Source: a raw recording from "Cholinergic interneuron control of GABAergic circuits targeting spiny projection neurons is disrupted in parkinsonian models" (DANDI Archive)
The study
The authors ask how striatal cholinergic interneurons, which release acetylcholine, act on GABAergic interneurons that regulate spiny projection neurons, and compare healthy mice with mouse models of Parkinson's disease.

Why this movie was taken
It is one of many repeated trials, collected to compare electrically evoked acetylcholine release between control and model mice; it was not chosen for what it shows. This is a control male C57BL/6 mouse (mouse 3, slice 2, field 2, trial 1), in a live 280 µm sagittal slice of striatum. Two-photon imaging (920 nm) shows GRAB-ACh3.0, a membrane sensor that brightens on binding extracellular acetylcholine. Left: fluorescence, fixed contrast. Right: dF/F against the 3 s before the pulse, black -20% to white +150%, more heavily smoothed. The scanned disc is 50 µm across (0.13 µm pixels); corners and central dot are unscanned. The clip runs 0 to 10.48 s, 205 frames, about 0.05 s apart. One electrical pulse is logged at 4.95 s, from a bipolar electrode outside the field. Frames are smoothed over three in time; motion and bleaching are uncorrected; fine flicker is photon noise. Any drug in the bath is not stated here.

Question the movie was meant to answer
Does the sensor signal change around a single pulse and, if so, when, where and for how long?

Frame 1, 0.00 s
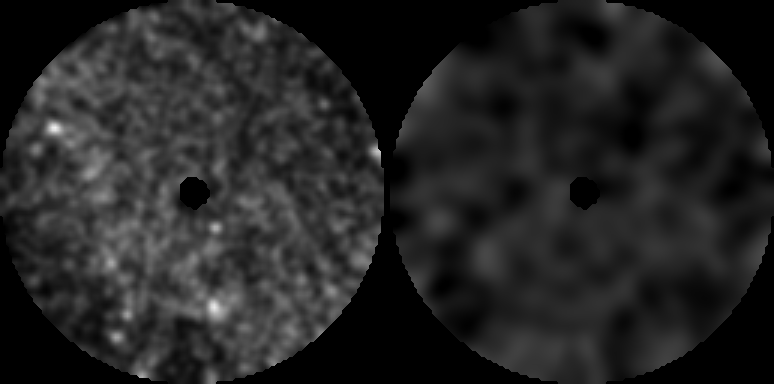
The striatal neuropil here is resting, nearly five seconds before the pulse, and acetylcholine is at whatever level the slice sustains unprompted. Cholinergic interneurons make up only about 1–2% of striatal neurons, but their densely branching axons supply most of the region's acetylcholine, and in other slice work many fire spontaneously at a few hertz. Their varicosities release transmitter that reaches nicotinic receptors on GABAergic interneurons and dopamine axons and muscarinic receptors on spiny projection neurons, until acetylcholinesterase breaks it down.

GRAB-ACh3.0, built on a muscarinic receptor, sits in cell membranes facing this extracellular space. Its fine-grained fluorescence fits a felt of thin dendrites and axons; the few bright spots are probably sensor-rich membrane or autofluorescent material, and the dark patch at the lower edge may be an unlabelled soma or vessel. Brightness therefore mixes sensor density with bound acetylcholine and cannot give a resting concentration.

dF/F lies near zero throughout, with weak mottling that photon noise can explain, so no release event stands out. The pulse will test how much acetylcholine these axons release when driven together, directly or through excited inputs, and how quickly the tissue clears it.

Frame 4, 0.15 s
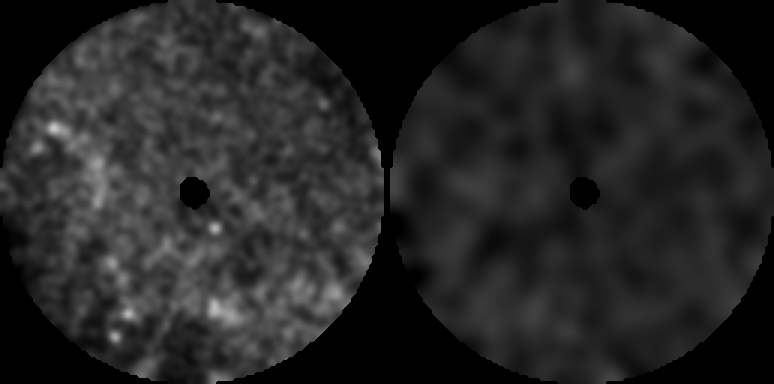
The cholinergic axons are still in their unprompted state, and acetylcholine around these membranes has not measurably changed. GRAB-ACh3.0 dF/F stays near zero across the neuropil; its faint patches rearrange from frame to frame, and none grows or spreads from a point as a release site should. Spontaneous firing may continue, but release from scattered varicosities, quickly hydrolysed by acetylcholinesterase, could be too small or too local to rise above photon noise here. This stretch therefore cannot tell silence from low tonic release.

The sensor-bearing membranes keep their places. A curved strand beside the brightest spot, probably a neurite or the edge of a cell, stands out to the same degree as before, while the bright spot near the lower dark patch loses about a seventh of its brightness. A change of that size in so small a spot is within reach of photon noise, greatest in the less-smoothed first frame, so it needs neither acetylcholine binding nor movement of the tissue.

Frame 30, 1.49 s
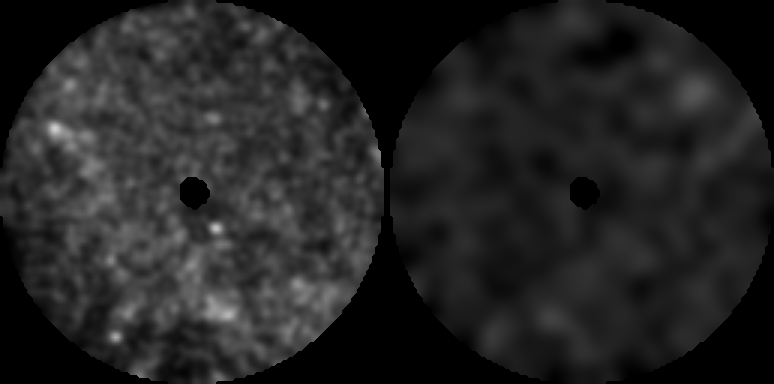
Acetylcholine across this patch of striatum remains at its unprompted level, with no field-wide release more than three seconds before the pulse. GRAB-ACh3.0 dF/F stays near zero almost everywhere; the field as a whole loses 1–2% through this stretch, as sensor bleaching at the start of scanning probably would.

The one candidate for local release is a patch a few micrometres wide toward the upper right edge, up roughly 30% at 1.49 s, with a matching brightening of the neuropil. A spontaneously firing cholinergic axon could release a small puff there. The patch is absent at 1.28 s and builds over only about 0.1 s, and a nearby patch dips at the same moment, which acetylcholine binding would not explain. Single-patch rises of 20–30% turn up somewhere in most of these frames, so photon noise is at least as likely. True release should fall more slowly than it rises, because bound sensor outlasts free transmitter, and so should linger in the next frames.

The curved strand beside the brightest spot and the spots near the dark patch flicker only as much as photon noise predicts, so the tissue appears steady in the focal plane.

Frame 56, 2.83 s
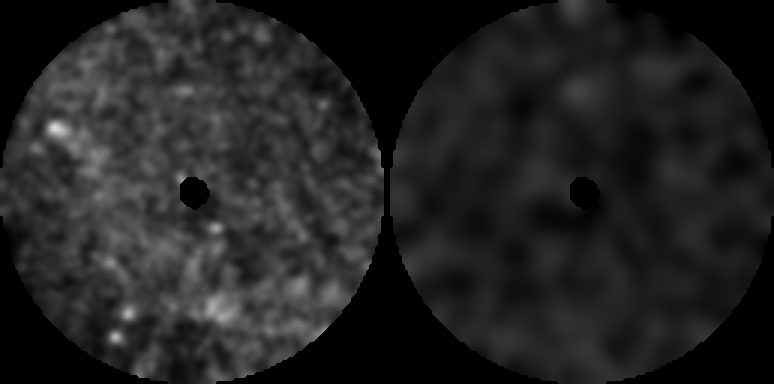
Acetylcholine stays at its unprompted level, and the candidate puff near the upper right edge now looks unlikely to have been release. GRAB-ACh3.0 at that site falls from about 30% to 5% within 0.1 s, as fast as it rose. A weaker patch lies further out along the rim at 1.70 s and is gone by 2.16 s. Acetylcholine from a varicosity should fade or spread from its source rather than vanish there and reappear beside it, so photon noise is the better reading. The new faint patch above the centre at 2.83 s is no stronger and needs the same caution.

The spot near the dark patch varies in brightness within the range photon noise predicts, so its membrane was not lost.

From about 1.95 s these frames also supply the dF/F baseline, so their average is zero by construction. The field lost about 2% until roughly 1.5 s and then levelled off. An early settling of that kind fits bleaching better than falling acetylcholine, though the sensor alone cannot prove that tonic acetylcholine is steady.

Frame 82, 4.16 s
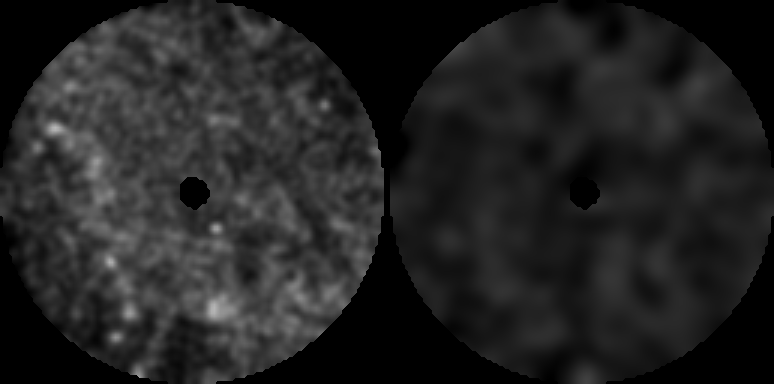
The cholinergic axons still produce no detectable release event less than a second before the pulse, and acetylcholine holds its unprompted level. The faint patch above the centre at 2.83 s is gone by 2.93 s, falling as quickly as it rose. Sensor that has bound acetylcholine should empty more gradually than that, so the patch was probably noise. Later GRAB-ACh3.0 patches, such as those near the right edge at 3.49 s, are equally weak and do not persist from one sampled moment to the next.

This steadiness does not mean the axons are silent. Cholinergic interneurons in slices fire slowly and irregularly at about 3–10 Hz without any input [PMC8878708]. If they are firing out of step, the overlap of many small puffs would probably blend into a constant background already counted in the baseline. What these frames argue against is a large, synchronous spontaneous release.

The curved strand is visible again, most clearly at 3.49 s, so it is a lasting membrane structure whose visibility varies with noise.

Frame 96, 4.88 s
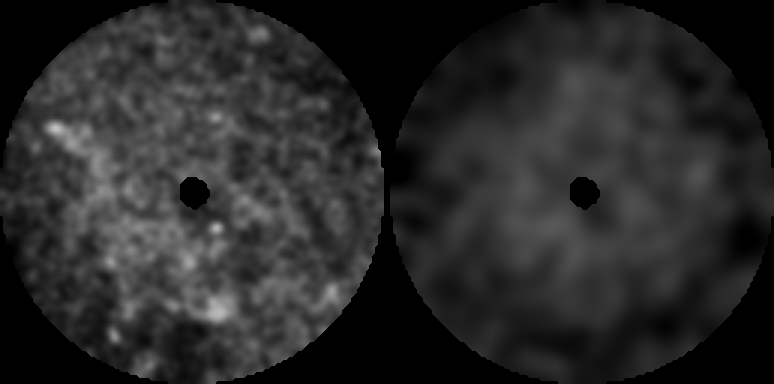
The first field-scale acetylcholine signal appears here, probably the leading edge of release evoked by the pulse. GRAB-ACh3.0 stays near its unprompted level through 4.78 s. At 4.88 s dF/F is up roughly 20–30% across the central neuropil, far broader and more coherent than any earlier patch, while much of the outer rim stays near baseline.

The rise seems to precede the logged pulse at 4.95 s, but three-frame smoothing mixes in the next scan, which probably spans it, so this is not evidence of spontaneous release. The central pattern need not mark a release hotspot either: if the disc is scanned in a spiral from rim to centre, only the centre would have been sampled after the pulse.

A rise without a point source would fit many cholinergic varicosities releasing together, although a brief electrical artefact remains possible. Acetylcholine binding should persist and extend to the rim in the next frames.

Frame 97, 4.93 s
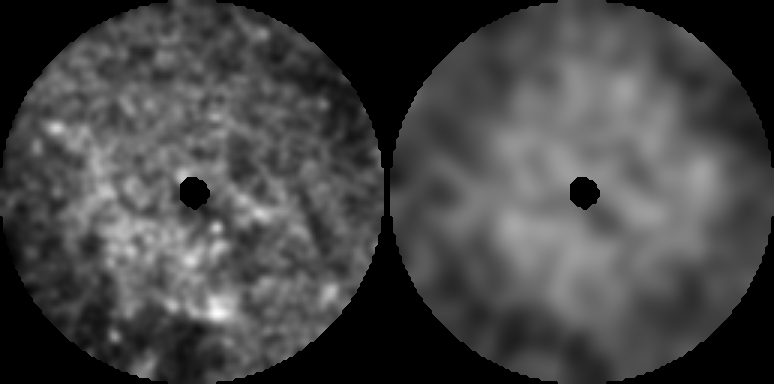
The cholinergic axons have now released acetylcholine together across the field: GRAB-ACh3.0 dF/F climbs from roughly 20% to 50–75% through most of the central neuropil, and the rim has begun to follow at about 10–35%. Persistence, growth and spread to the rim, as the previous note required, make a brief electrical artefact unlikely. The pulse probably fired many axons almost at once, letting calcium into their varicosities and triggering vesicle release.

No front spreads from a single source. The lagging rim fits an inward scan that sampled it before the pulse, and three-frame smoothing, which still includes pre-pulse tissue, makes the true rise steeper than shown.

The response is patchy at a scale of a few micrometres. It is weak over the dark patch at the lower edge and a dim pocket beside the unscanned centre, where membrane carrying sensor is probably sparse, so these gaps need not mean less acetylcholine. The rise also includes the sensor's own binding time, so its peak may still be ahead.

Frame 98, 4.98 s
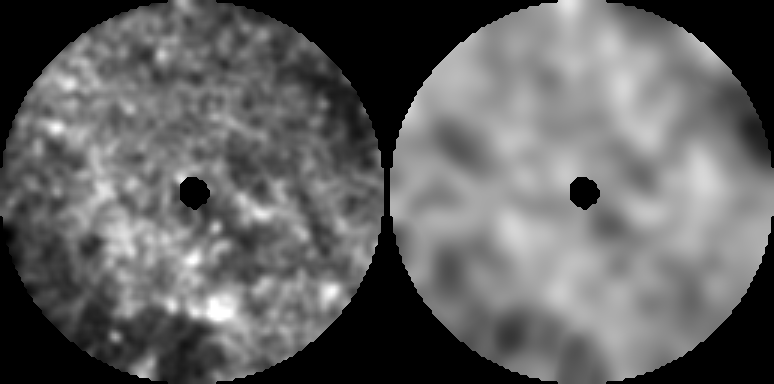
Acetylcholine is now bound to sensor across nearly the whole field. The rim has caught up, with GRAB-ACh3.0 dF/F jumping from about 25% to over 70% on average, while the centre climbs more slowly, from 50–75% to roughly 70–105%. This rim catch-up supports the scan-order explanation. Free diffusion over 25 µm would probably take hundreds of milliseconds, so release from many varicosities within the field fits better than outward spread from a central source.

The slowing centre suggests that most release is over and the sensor is nearing its peak, although three-frame smoothing blurs that timing.

Weak pockets persist at the lower dark patch, beside the unscanned centre, at the right edge, and in an oblong strip at upper left already visible at 4.93 s. These probably mark cell bodies, processes or vessels with little responsive membrane, rather than areas without acetylcholine. The bright spot beside the lower dark patch brightens with its surroundings, so it probably carries working sensor rather than only autofluorescence.

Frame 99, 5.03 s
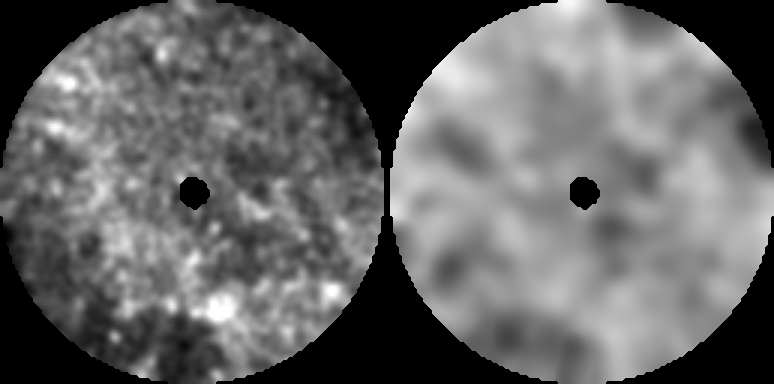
Clearance and unbinding now seem to be overtaking new release in the central neuropil, where GRAB-ACh3.0 dF/F slips from roughly 70–105% to 60–95%. The fall is broad, although small enough that the next frames must confirm it. Acetylcholinesterase is probably hydrolysing transmitter between the membranes as the single synchronous burst ends, and sensor molecules that lose acetylcholine are not all being reoccupied.

Much of the rim still gains signal, so the field average is at its peak, a little over 80%. This need not mean longer release at the rim: an inward scan would sample the rim earlier after the pulse than the centre, so the rim should turn down next. The upper-left rim is highest, near 100% on average and above 120% in places. A circular scan samples the whole rim at about the same time, so scan order cannot explain that lead; denser release sites, more responsive membrane or lower background fluorescence could.

The oblong strip, the pockets beside the unscanned centre and the lower and right edges remain weak. Their fixed positions support structural gaps in responsive membrane. Receptor activation on neighbouring interneurons is expected now, but this sensor cannot show it.

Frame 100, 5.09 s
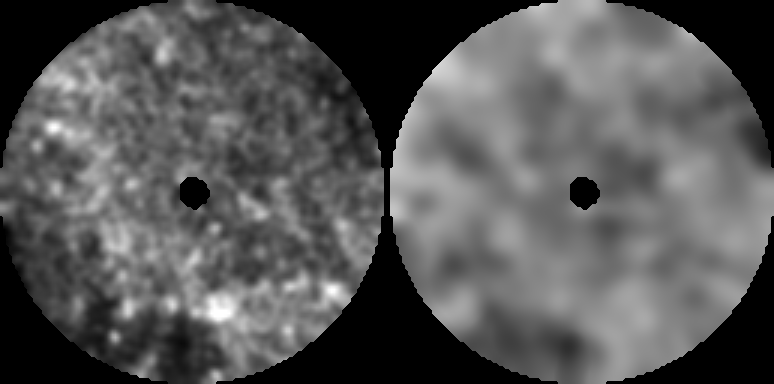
Acetylcholine clearance now outpaces release across the whole field, confirming the downturn. GRAB-ACh3.0 dF/F falls from about 60–95% to 45–75% in the central neuropil, and the rim falls too, as an inward scan predicted. The upper-left rim also drops, though it remains highest at roughly 70–100%, so denser release or more responsive membrane there remains possible.

The near-simultaneous fall, without signal moving outward, fits clearance working throughout the tissue better than transmitter leaving from one edge. In striatal slices an acetylcholinesterase inhibitor lengthens the decay of this sensor's evoked signal [PMC13449880], so hydrolysis probably matters here. Modelling gives diffusion the larger part within micrometres and milliseconds of each release site [PMC8878708], so diffusion away from each varicosity probably helps.

The field loses about a fifth of its signal in 0.05 s. Because bound sensor lags free acetylcholine, the transmitter itself has probably fallen further than the fluorescence. The weak pockets keep their places, again suggesting sparse responsive membrane.

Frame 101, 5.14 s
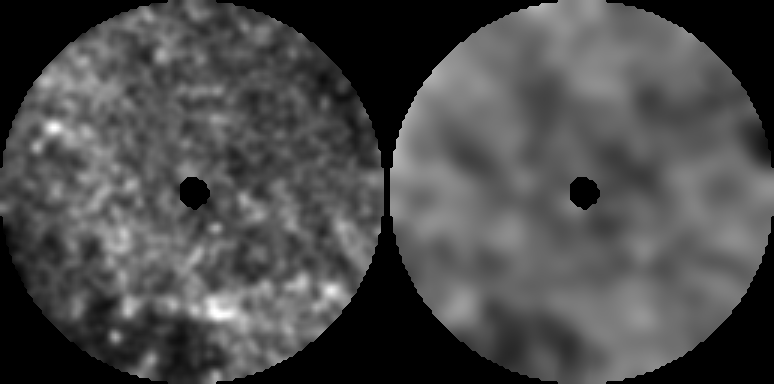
Acetylcholine keeps clearing, with no sign of a second wave of release about 0.2 s after the pulse. GRAB-ACh3.0 dF/F falls from roughly 45–75% to 30–60% across the central neuropil, around half its peak, while the field as a whole keeps about 60%. This drop is slightly smaller than the last, as expected when bound sensor empties in proportion to what remains. Acetylcholinesterase and diffusion have probably removed most of the free transmitter already, so the sensor's own unbinding may increasingly set the pace.

The upper-left rim falls too, to about 50–75%, but still leads. Because centre and rim shrink by similar proportions, clearance is probably similar in both. That leaves denser release, more responsive membrane or lower background fluorescence as possible causes of the difference.

The weak pockets, including a diagonal band beside the unscanned centre, fade along with their surroundings. No patch holds its signal against the general decline, so nothing points to a varicosity cluster that keeps releasing.

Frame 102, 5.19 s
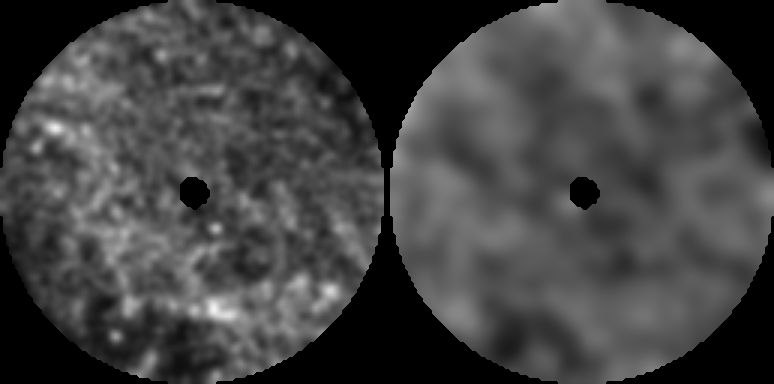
Acetylcholine continues to clear about 0.24 s after the pulse, and the cholinergic axons show no renewed release. GRAB-ACh3.0 dF/F in the central neuropil falls from roughly 30–60% to 20–45%, a little over a third of its peak. The drop is smaller in points than the earlier steps but similar in proportion, so the sensor is still emptying steadily, with a time constant of about 0.2 s at this stage. That is an upper bound on how long free acetylcholine lasts, because acetylcholinesterase can remove it before the sensor lets go.

The upper-left rim falls to about 35–65% and still leads. The lower right dims by about a third in this step while the left side loses about a fifth. Clearance may be quicker toward the lower right, but one step could also be noise.

In other striatal work, acetylcholine acts on muscarinic autoreceptors to restrain further release, and interneurons can pause after synchronous firing. If either lowers tonic acetylcholine here, the signal could next dip below its pre-pulse level.

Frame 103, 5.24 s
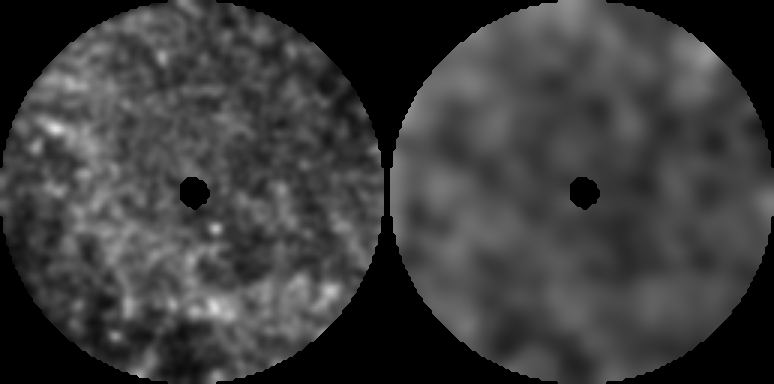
The tissue is still clearing acetylcholine about 0.3 s after the pulse, but each step is now smaller. GRAB-ACh3.0 dF/F in the central neuropil slips from roughly 20–45% to 15–40%, and the upper-left rim falls to about 30–55%. This slowing fits the last bound sensor emptying in proportion to what remains, with acetylcholinesterase probably keeping free transmitter too low to refill it. The two sides of the field, which peaked equally, have begun to part: the left half keeps about 33% and the right about 27%, so acetylcholine seems to leave the right side faster. The average signal remains above the pre-pulse level, so a pause or autoreceptor brake has not produced a dip; residual bound sensor could hide one.

A small patch at the upper right rim rises from about 45% to 60% while its surroundings dim. Continued local release is possible, but new dark spots appear nearby, and the membrane there is dim enough for noise of similar size. Weak spots are therefore less safely read as fixed structural gaps now that the evoked signal is small.

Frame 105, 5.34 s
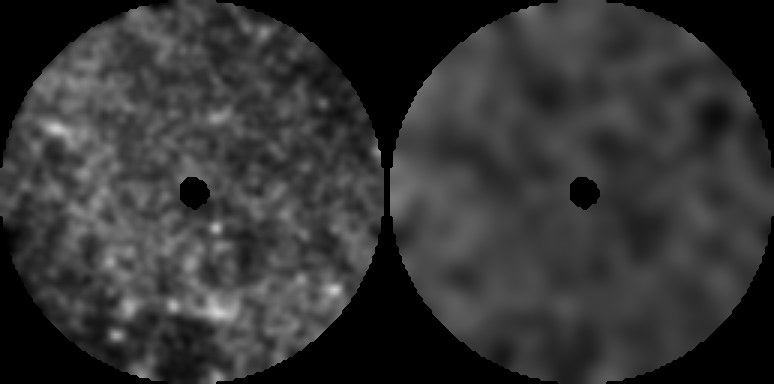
The tissue is approaching its pre-pulse acetylcholine level about 0.4 s after the pulse, but has not fully returned. GRAB-ACh3.0 dF/F slips from roughly 15–40% to 10–25% across the central neuropil, and the left and upper-left rim to about 30%. The shrinking steps fit the last occupied sensor letting go, with acetylcholinesterase probably preventing much rebinding.

The raised patch at the upper right rim drops to about 15%, weakening the case for continued local release. Nearby, a small spot falls slightly below baseline. A cholinergic pause should lower tonic acetylcholine broadly, so this lone spot is more likely noise; smoothing can carry it across neighbouring frames.

The left half now keeps about 30% of its peak and the right about 24%, although both peaked alike. Denser release, more responsive membrane or background fluorescence would raise or lower a whole response without slowing its fall, so they do not explain this by themselves. Slower clearance, slightly prolonged release or longer sensor occupancy on the left could, and one trial cannot separate them.

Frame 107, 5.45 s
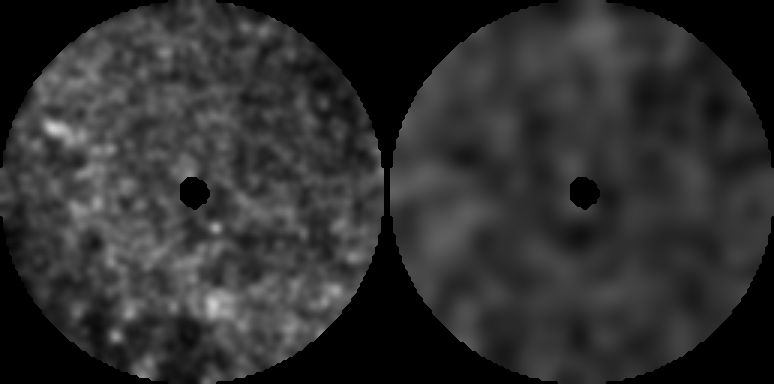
The tissue has cleared most of the evoked acetylcholine about 0.5 s after the pulse, leaving a small residue on the sensor. GRAB-ACh3.0 dF/F slips from roughly 10–25% to 5–20% across the central neuropil, only slightly more than the mottling, so the field average, now near 15%, says more than any patch. The left half still keeps more than the right, about 17% against 12%, with neuropil midway down the left rim highest at about 25%. Because the two halves peaked alike, this continues the slower fall on the left rather than marking fresh release.

The upper right comes closest to baseline. Its small dark spot weakens, and a broader dim patch appears beside it. A local fall in tonic acetylcholine is possible, but baseline fluorescence is low there, which makes dF/F noisier. With the field average still clearly raised, there is no evidence yet of a cholinergic pause.

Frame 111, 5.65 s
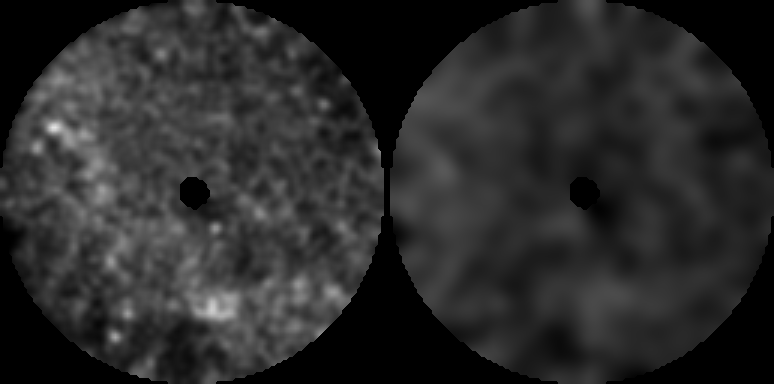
The tissue still carries a small residue of evoked acetylcholine signal about 0.7 s after the pulse. GRAB-ACh3.0 dF/F averages 9–10% over the field, about an eighth of its peak: most of the central neuropil lies near 5–10%, while the left rim keeps nearly 20%. The fall has become much slower than the main decline. A few sensors releasing acetylcholine slowly, traces of transmitter escaping acetylcholinesterase, or resumed unsynchronised firing could each produce such a tail, and these weak signals cannot separate them.

The dim patch at upper right shifts and partly refills, while a new one forms beside the unscanned centre. A cholinergic pause should lower the whole field together, so these scattered patches are probably noise, and the average shows no dip below baseline. The curved strand beside the brightest spot stands out again because the neuropil around it, which roughly doubled in brightness at the peak while the strand rose by half, has dimmed. The strand therefore probably carries proportionally less responsive sensor or more background fluorescence.

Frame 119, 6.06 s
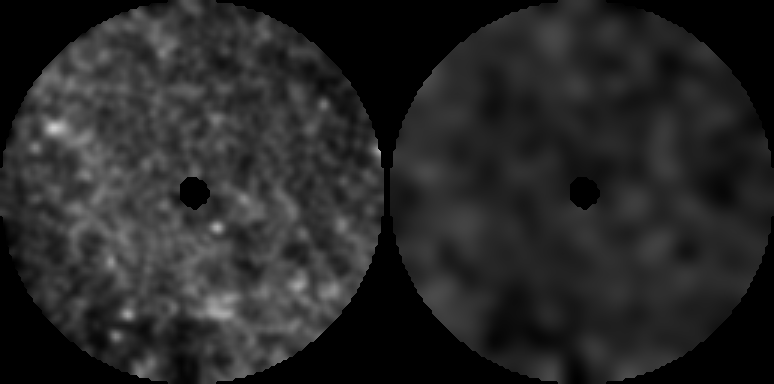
The tissue has not quite returned to its pre-pulse acetylcholine level 1.1 s after the pulse. GRAB-ACh3.0 dF/F averages about 5% over the field, five or more times the pre-pulse fluctuation of that average, and it stayed near 6% from about 5.75 to 6.0 s before easing down. The residue is spread through most of the field, with the left side slightly ahead. Slow sensor emptying alone should keep falling, so this near-plateau may mean that some acetylcholine still reaches the sensor, either transmitter that escaped acetylcholinesterase or axons firing again out of step. One trial cannot decide, and noise shapes steps this small.

No cholinergic pause is evident, because the field stays above rather than below baseline. A small or brief fall in tonic acetylcholine could still be hidden by sensor lag.

Weak raised patches along the left side appear and shift within a few tenths of a second, so they do not establish renewed release. A dim area beside the lower dark patch recurs from about 5.91 to 6.06 s without keeping one position. Noise amplified by low baseline fluorescence explains this better than a local loss of acetylcholine.

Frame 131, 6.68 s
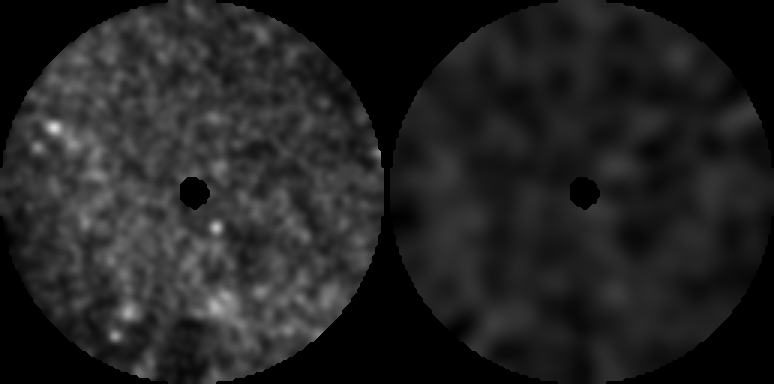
The striatal tissue completes its return to about the pre-pulse acetylcholine level between 1.1 and 1.7 s after the pulse. GRAB-ACh3.0 dF/F averaged over the field falls from about 5% at 6.06 s to 3% at 6.37 s and reaches zero by roughly 6.5 s, where it stays to 6.68 s. The slight dimming of the field is therefore the end of the evoked tail, not a dip below baseline, and it is no evidence of a cholinergic pause. The left side hardly leads any more, as expected if the last traces of the response have gone. The single burst leaves no lasting change that this sensor can resolve.

The axons show no rebound release: a weak ring on the left at 6.16 s and a patch there at 6.37 s each vanish by the next sampled moment. The dim area beside the lower dark patch shifts and largely refills by 6.27 s, further supporting noise. Vesicle refilling and receptor effects on neighbouring interneurons may continue, but this sensor cannot report them.

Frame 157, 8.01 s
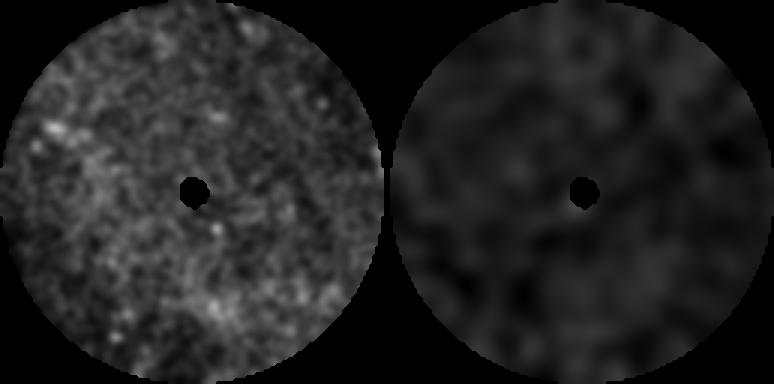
The striatal tissue stays at about its pre-pulse acetylcholine level from 1.7 to 3.1 s after the pulse, with no second release and no clear collective dip. GRAB-ACh3.0 dF/F remains near zero, the field average drifting from 0 to about −1 to −2%. A slide of that pace also ran through the seconds before the pulse, so bleaching explains it. In other striatal work, cholinergic pauses last about 200–300 ms [PMC8878708], and no brief fall and recovery of the whole field appears here.

Local changes do not behave like release or its loss. Dark spots at the left rim at 7.14 and 7.55 s are absent at 7.35 s, and the small raised patch beside the unscanned centre stands out only around 8.01 s, where the scan edge may add noise. The curved strand and single bright spots vary only as photon noise predicts. Out-of-step firing may have resumed, but a steady background would hide it.

